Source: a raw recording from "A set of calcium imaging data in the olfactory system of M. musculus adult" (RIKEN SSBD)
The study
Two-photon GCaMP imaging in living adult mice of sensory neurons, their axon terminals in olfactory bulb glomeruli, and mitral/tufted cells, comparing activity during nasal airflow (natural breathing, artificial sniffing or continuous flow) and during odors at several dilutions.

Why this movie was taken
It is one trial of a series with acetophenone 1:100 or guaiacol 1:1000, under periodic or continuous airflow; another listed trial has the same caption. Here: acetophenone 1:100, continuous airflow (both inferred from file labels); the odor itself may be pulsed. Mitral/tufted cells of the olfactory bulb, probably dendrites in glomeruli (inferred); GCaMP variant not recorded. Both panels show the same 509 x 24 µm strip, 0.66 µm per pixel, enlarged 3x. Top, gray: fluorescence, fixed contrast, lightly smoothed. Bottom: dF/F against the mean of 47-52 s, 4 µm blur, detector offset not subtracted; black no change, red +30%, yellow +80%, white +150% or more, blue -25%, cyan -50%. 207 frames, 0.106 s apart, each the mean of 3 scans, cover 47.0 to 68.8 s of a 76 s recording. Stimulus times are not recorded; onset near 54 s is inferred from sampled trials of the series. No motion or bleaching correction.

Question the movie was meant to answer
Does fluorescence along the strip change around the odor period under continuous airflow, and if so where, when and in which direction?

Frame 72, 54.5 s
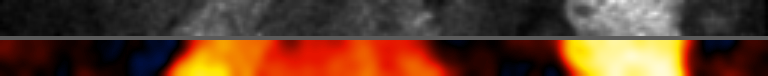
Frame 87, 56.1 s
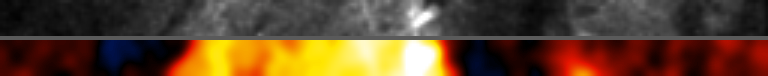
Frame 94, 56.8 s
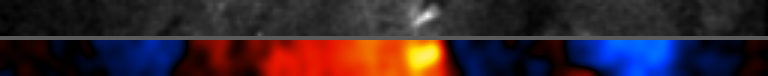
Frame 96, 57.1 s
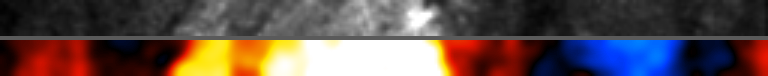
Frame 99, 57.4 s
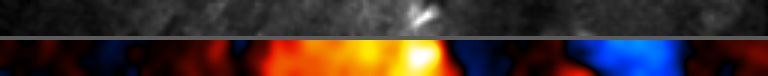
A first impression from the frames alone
One prolonged burst collapses into suppression of at least 12 s while the odor still drives neighbors. The territory holds one broad excitation across the first two pulses instead of pulsing deeply, collapses by about 56.1 s, and falls below reference by 56.3 s while the long stretch still bursts. It reaches about 35-40% below reference, stays low long after the pulses end, partly recovers by 66-67 s, then relapses. Strong drive can silence sensory neurons through depolarization block or adaptation, which would also remove tonic glutamate release. That is an inference here; strong periglomerular or presynaptic inhibition is the main alternative. Broad excitation followed by silence below baseline may mark the glomerulus most sensitive to this odor.

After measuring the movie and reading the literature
A strong odor silences the glomerulus it excites
In one mouse, in 3 of 3 trials with strong acetophenone and 0 of 3 with guaiacol, one smell-processing unit (an olfactory glomerulus) fired a brief burst and then fell almost silent for about seven seconds or more, while a neighboring unit kept following the odor pulses; why it falls silent was not tested.

What cannot be tested comes first: these files hold no sensory-terminal or glutamate signal, no dilution series and no stimulus trace, so the cause is inferred. All trials are one strip in one animal.

The large bright territory behaves like one glomerulus. With acetophenone it stays high for about one second, then collapses with shrinking ripples at the pulse rhythm. It is below reference from 56.2 s while the long stretch still peaks above +4 to 60.1 s. The low reaches -0.63 in the gray panel or -36% in the bottom panel, eases to -20% near 66 s and deepens again to -28%. The first reader was essentially right, with corrections: the burst is not pulse-free, a second glomerulus also collapses, and the flat low lasts about 57-64.5 s.

It happens in 3 of 3 acetophenone trials and 0 of 3 guaiacol trials. The glomerulus is not merely dimmer. Dimming predicts covariance of 36, 56 and 107 between its halves in 50, 49 and 52; measured values are 5.4, 0.1 and -0.5, and the second glomerulus behaves alike. In the one periodic acetophenone trial its airflow rhythm falls from 31-35 to 0.7 (12.8 expected from dimming), while a neighbor stays at 56, and the rhythm is back by 67-69 s.

Several measurements limit the reading. After guaiacol the territory's airflow rhythm also falls, to 9.6, and another region falls after both odors, so loss of airflow following is graded. A small ripple persists in the low while odor is on. The territory's lead over the other responders with acetophenone is 25-62 ms, less than one frame, so highest sensitivity is not shown. In trial 52 the long stretch keeps pulsing after 61 s, suggesting lingering odor.

I read this as loss of incoming drive after overstrong excitation, mainly peripheral at about 60%, with depolarization block and adaptation not separable. Presynaptic or periglomerular inhibition is the chief rival. The nearest paper opened shows strong odor turning pulse-following glutamate signals into adaptation, and suppression generally accompanying lower glutamate. Habituation elsewhere is peripheral, and burst-then-silence occurs in sensory neurons lacking OMP. What remains new against the passages read is narrow: joint near-abolition of spontaneous fluctuation and airflow following, and a repeated partial recovery with relapse. The source paper and Lecoq 2009 could not be opened and may contain it. Decisive tests: image sensory terminals across dilutions, and stimulate the nerve during the low.

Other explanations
1. Presynaptic (GABA-B/D2) or periglomerular inhibition, about 0.22. FOR: would also remove airflow and spontaneous signals; reduced airflow following elsewhere could reflect inhibition. AGAINST: in the 2 continuous trials the deep low continues about 4 s after the last visible pulse; strong pulsed guaiacol excitation of the same glomerulus gives only a shallow dip; a check reports little suppression without glutamate loss. Not tested here.
2. Postsynaptic afterhyperpolarization, block or depression in tufted/mitral or external tufted cells, about 0.12. FOR: only postsynaptic calcium is imaged. AGAINST: guaiacol gives a similar peak (0.74 against 0.75) without silence; indicator saturation could hide stronger acetophenone drive, so this is weak.
3. Lateral inhibition from neighbors, about 0.04. AGAINST: the long stretch is equally active with guaiacol without silencing the territory.
4. Focus, motion, bleaching or hemodynamics, about 0.02. AGAINST: odor-specific 3 of 3 against 0 of 3, reversible, and fluctuation falls below the dimming prediction.
5. Lingering odor would prolong block or adaptation rather than replace them. Hint: in 52 the long stretch still pulses after 61 s and the territory recovers later (about 67 s against 64.5 s). No odor trace to test it.

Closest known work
Nearest opened: PMC8059884 (passages read), mouse glutamate and calcium imaging on mitral/tufted dendrites. Same: higher concentration turns inhalation-following signals into strongly adapting ones; suppression below baseline goes with reduced glutamate, with sensory adaptation among the proposed causes. Left as new against the passages read: near-abolition of spontaneous fluctuation (3 of 3 trials) and of airflow following (1 of 1 periodic trial) after the odor burst, and partial recovery with relapse (2 of 2 continuous trials).
- Lecoq et al. 2009, PMC6666444 (not in the open collection), known only through checks: fast peripheral adaptation of the rat glomerular response at high odor concentration. Probably nearest in mechanism and could contain this.
- PMC4585128 (passages read): habituation after 30 s of odor, nerve-evoked responses spared. Differs: partial habituation of later responses.
- PMC7198493 (passages read): repeated odor, cAMP or mechanical stimulation silences sensory neurons lacking OMP after burst firing. Differs: single-neuron recordings, knockout-dependent.
- PMC7335155 (passages read): mixture antagonism; a different phenomenon.
- PMC9352350 (passages read): a dorsal glomerulus highly sensitive to acetophenone; no silencing in those passages.

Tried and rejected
- Could processing have produced it? Averaging 3 scans (0.106 s) cannot create a multi-second low and still resolves 0.6 s pulses. Strip averaging hides single dendrites, so 'silent' means the territory average. The 47-52 s reference makes ongoing activity count as zero, so part of the blue is loss of ongoing activity, as claimed. Smoothing can inflate half-half covariance, but equally before and during the low. The offset changes percentages, not direction. The excerpt ends at 68.8 s of 76 s, so final recovery is unseen.
- Pure dimming (focus, absorber): predicts covariance 36, 56 and 107 in the big territory in 50, 49 and 52; measured 5.4, 0.1 and -0.5. Rejected.
- Slow indicator decay rejected; display clipping minor. GCaMP saturation not excluded.
- Drift: outside structures still.
- 'Holds one excitation instead of pulsing': weakened.
- 'Odor still drives neighbors': true of the long stretch, not of the second glomerulus.
- 'At least 12 s': below reference for over 12 s, but the flat low is about 57-64.5 s.
- Left edge (x 572-586) keeps pulsing and was excluded; a neighboring structure is likely mixed in.
- A 0.6 s ripple of 5.9 x1e-3 persists in the low while the odor is on: residual response or light from neighbors, so silence is complete only after the pulses.
- In continuous trials the 0.6 s amplitude has no fixed airflow rhythm behind it and is not evidence for airflow loss.

